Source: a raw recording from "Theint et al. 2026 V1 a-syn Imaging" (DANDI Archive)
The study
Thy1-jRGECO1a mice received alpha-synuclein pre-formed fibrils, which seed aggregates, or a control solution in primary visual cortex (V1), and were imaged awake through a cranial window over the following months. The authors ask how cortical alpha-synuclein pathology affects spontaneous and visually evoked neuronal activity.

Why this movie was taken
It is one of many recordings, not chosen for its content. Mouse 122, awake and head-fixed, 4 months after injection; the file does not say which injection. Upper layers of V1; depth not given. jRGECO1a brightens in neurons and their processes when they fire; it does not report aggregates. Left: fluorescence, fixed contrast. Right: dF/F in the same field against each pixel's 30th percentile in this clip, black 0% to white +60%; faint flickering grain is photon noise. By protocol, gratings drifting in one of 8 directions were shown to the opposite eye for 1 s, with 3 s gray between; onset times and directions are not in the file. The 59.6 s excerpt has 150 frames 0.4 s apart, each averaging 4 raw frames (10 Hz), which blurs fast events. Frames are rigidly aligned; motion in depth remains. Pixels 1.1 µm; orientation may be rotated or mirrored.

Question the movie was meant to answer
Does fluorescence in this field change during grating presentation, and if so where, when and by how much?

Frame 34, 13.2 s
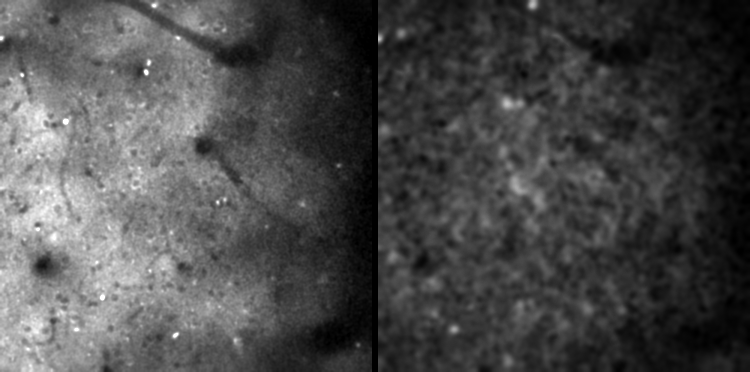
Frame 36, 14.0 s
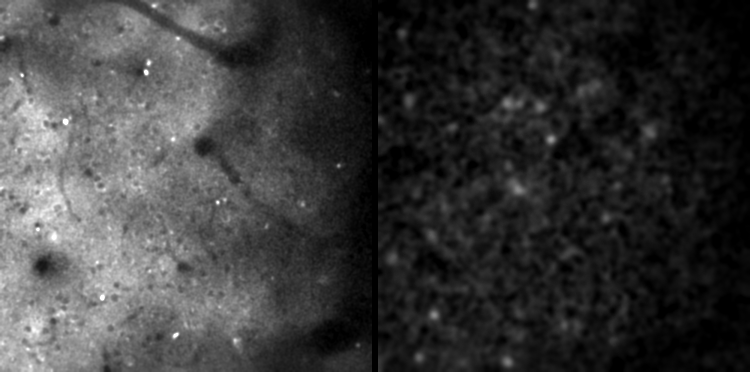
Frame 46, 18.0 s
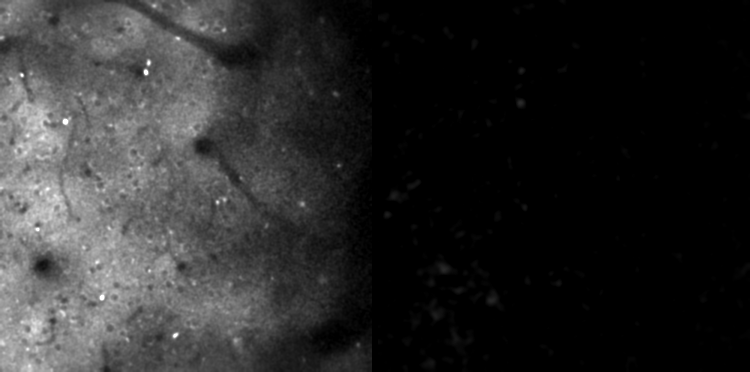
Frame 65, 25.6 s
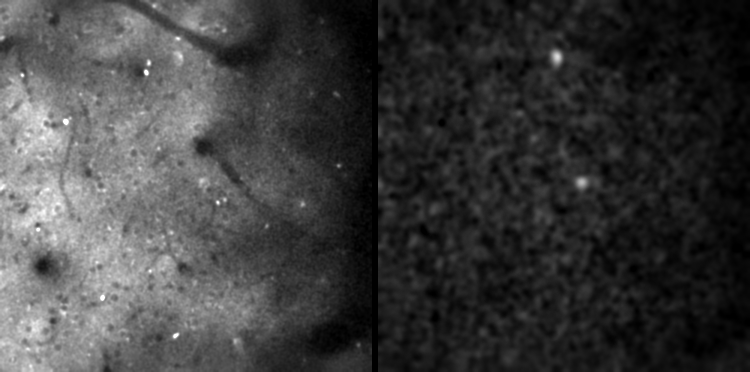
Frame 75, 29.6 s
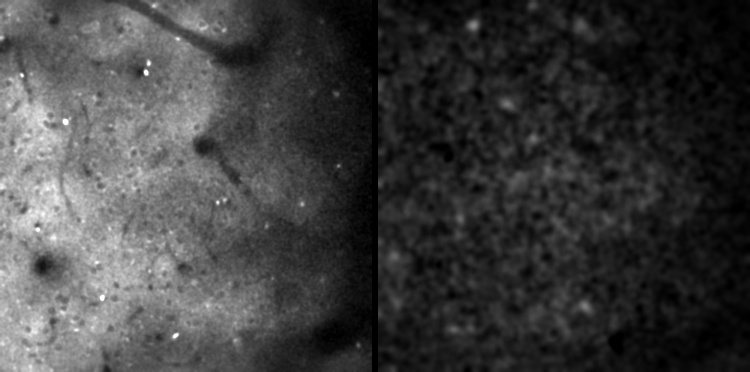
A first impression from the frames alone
Cell sets seem to return after about 32 s, which is eight 4 s cycles, as a fixed order of 8 directions would produce. The notes record recurrence but not its spacing. The 12.0-13.6 s event and the 44.8-46.0 s event, which share about ten bright positions, lie about 32 s apart. The two cells that dominate near 25.6 s fire again near 57 s, also about 32 s later. One upper-central cell fires near 13.2, 29.4 and 45.8 s, in steps of about 16 s. If the 8 directions ran in sequence, 32 s would bring back the same direction and 16 s the opposite drift of the same orientation, so these would be direction- and orientation-tuned cells. Stimulus tuning might then be recoverable from a file without stimulus labels. The evidence is mixed. The first two cycles (about 7-8% and 13%) have weak partners 32 s later (about 2% and 4%), the cell below the central vessel also fires near 5 s and at 46.0 s, and the clip holds fewer than two full 32 s periods. That the order was fixed is a guess.

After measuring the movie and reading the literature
V1 cells hint at a fixed grating order
In the visual cortex of awake mice shown striped patterns, some cells that light up at one pattern tend to light up again eight patterns (32 seconds) later, weakly in this movie and clearly in one other mouse, which hints that the eight directions were shown in a fixed repeating order, although no stimulus log was available to test this.

Neurons in mouse primary visual cortex are tuned to the direction or orientation of a drifting grating (established). If eight directions came in a fixed order, one every 4 s, the same cells should light up together every 32 s, and orientation-tuned cells every 16 s as well. The first reader suspected this from a few look-alike events. The deciding tests, comparison with the stimulus log and use of the full recordings, could not be run.

This movie alone does not settle it. The field is clearly paced at 4 s. Matching the local response maps of the cycles, spacings of 8 and 4 cycles are modestly raised (z about 2), but after allowing for having searched ten spacings the 8-cycle peak has p 0.083. It rests mostly on one match, 12.4 with 44.4 s, shared by 6 of 59 spots where about 3 were expected. One named cell does fire near 13, 29 and 46 s, but also at 53.6 s; the pair said to fire at 25.6 and 57 s fails for both cells. Tissue shift and processing are unlikely causes.

Among three other grating movies, one is clear. In mouse 969 the 8-cycle recurrence appears in 32 of 32 settings and survives the search correction at two of three onsets; single cells repeat their profiles. The second field of mouse 122 agrees only at its best onset (p 0.17 corrected), and mouse 600 shows nothing. Both fields of mouse 122 favour pairing cycles four apart, which suits orientation tuning but also a plain 16 s repeat. Neither of two spontaneous movies shows the 8-cycle effect.

In mouse 969 the best circular order of the eight positions is a 135-degree step, first of 2,520, whereas 45 degrees is near the bottom. Several reordered cells look smoothly tuned, others are noisy. This was found after looking, and there is evidence against it: nearly all the recurrence lies on one axis with a rhythm of about 10.7 s, and removing that axis abolishes it. The axis sets distinct cells against each other, so it is not a common gain, and simulated tuned cells also fail this test half the time; but a slow rhythm is not excluded.

What is seen is recurrence of cell patterns, clear in one of four grating movies. That a fixed stimulus order causes it is inferred: about 0.75 likely in mouse 969, 0.6 in mouse 122, not claimed for mouse 600 or the study as a whole. The nearest paper opened already shows tuned cells with this indicator and eight directions (PMC6181368); only the recovery of order without labels would be added, and the source Methods, which could not be read, may simply state it.

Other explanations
Randomised order with a chance match: about 0.35 for this movie alone; about 0.05 in mouse 969.
Rhythm of about 10.7 s (arousal, vasomotion, or two cell groups alternating) in mouse 969: about 0.2. For: recurrence lies on one component with 87% of its power at 8/3 cycles, and removing it ends the effect; simulated common gain always lost the effect this way, simulated tuned cells in half the runs. Against: that component consists of separate cells of opposite sign, not a common gain, and its score does not follow image shift (r -0.10) or brightness level (r 0.07), correlating only 0.37 with the evoked rise. Only 8 of 40 cells have over half their power at this harmonic, with phases in 6 of 8 bins.
16 s repeat in mouse 122, rather than 32 s: not separable from orientation tuning here.
Two look-alike arousal events at 12.4 and 44.4 s: about 0.15; the equally bright 4.4 s event matches poorly, but behaviour is not in the file.
Tissue displacement or focus change: about 0.03.
Processing: about 0.02. Averaging 4 raw frames makes each stimulus cycle exactly 10 frames, with no 32 s beat; the percentile baseline is constant in time; maps were recomputed from the fluorescence panel; identically processed spontaneous movies are negative. The excerpting does limit power: under two 32 s periods.
Sequential 45-degree order: disfavoured in mouse 969 (2,493 of 2,520) and mouse 122 (2,470; 2,478).

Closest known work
Nearest: PMC6181368 (opened). Thy1-jRGECO1a mice, V1, gratings in 8 directions, tuned cells over 5 trials. Same indicator and response; there the stimuli are known. Left as new here: only an attempt to infer trial order without labels.
PMC4040453 (opened): 10 repeats of 8 grating directions, population decoding by templates; same principle, but with labelled trials.
PMC9981605 (opened): random against predictably rotating gratings in V1; ordered gratings, but order known and question is expectation.
PMC8643497 (opened): alpha-synuclein fibrils, two-photon imaging in somatosensory cortex; no gratings.
PMC12324519 (source paper): not readable.

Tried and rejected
Spot-overlap test: lag 8 p 0.02 in main and mouse 969, but p 0.38 in the second mouse 122 field (lag 4 there p 0.0006).
Same best cycle on both passes: 17/60 main, 10/60 second field (chance 8.6), 17/60 mouse 969, 12/60 mouse 600; spontaneous 14/60 and 7/60; chance otherwise 10. Too weak to use.
Rank of the true order for cell profiles: 47 of 720 main, 121 of 5,040 second field, 10 of 720 mouse 969.
Removing 1-3 components from mouse 969 maps: lag 8 and the third harmonic vanish, which counts against the step reading, though the control shows the test also removes real tuning in half of runs.
135-degree spacing inside each half, mouse 969: lags 3 and 5, p 0.077/0.050/0.017 first half and 0.002/0.001/0.001 second half by onset.
Matching cycles across the two mouse 122 recordings: different fields.
First simulation failed because its fixed noise order was biased; rerun with shuffled noise.
Onsets, settings and harmonics were not all corrected for.

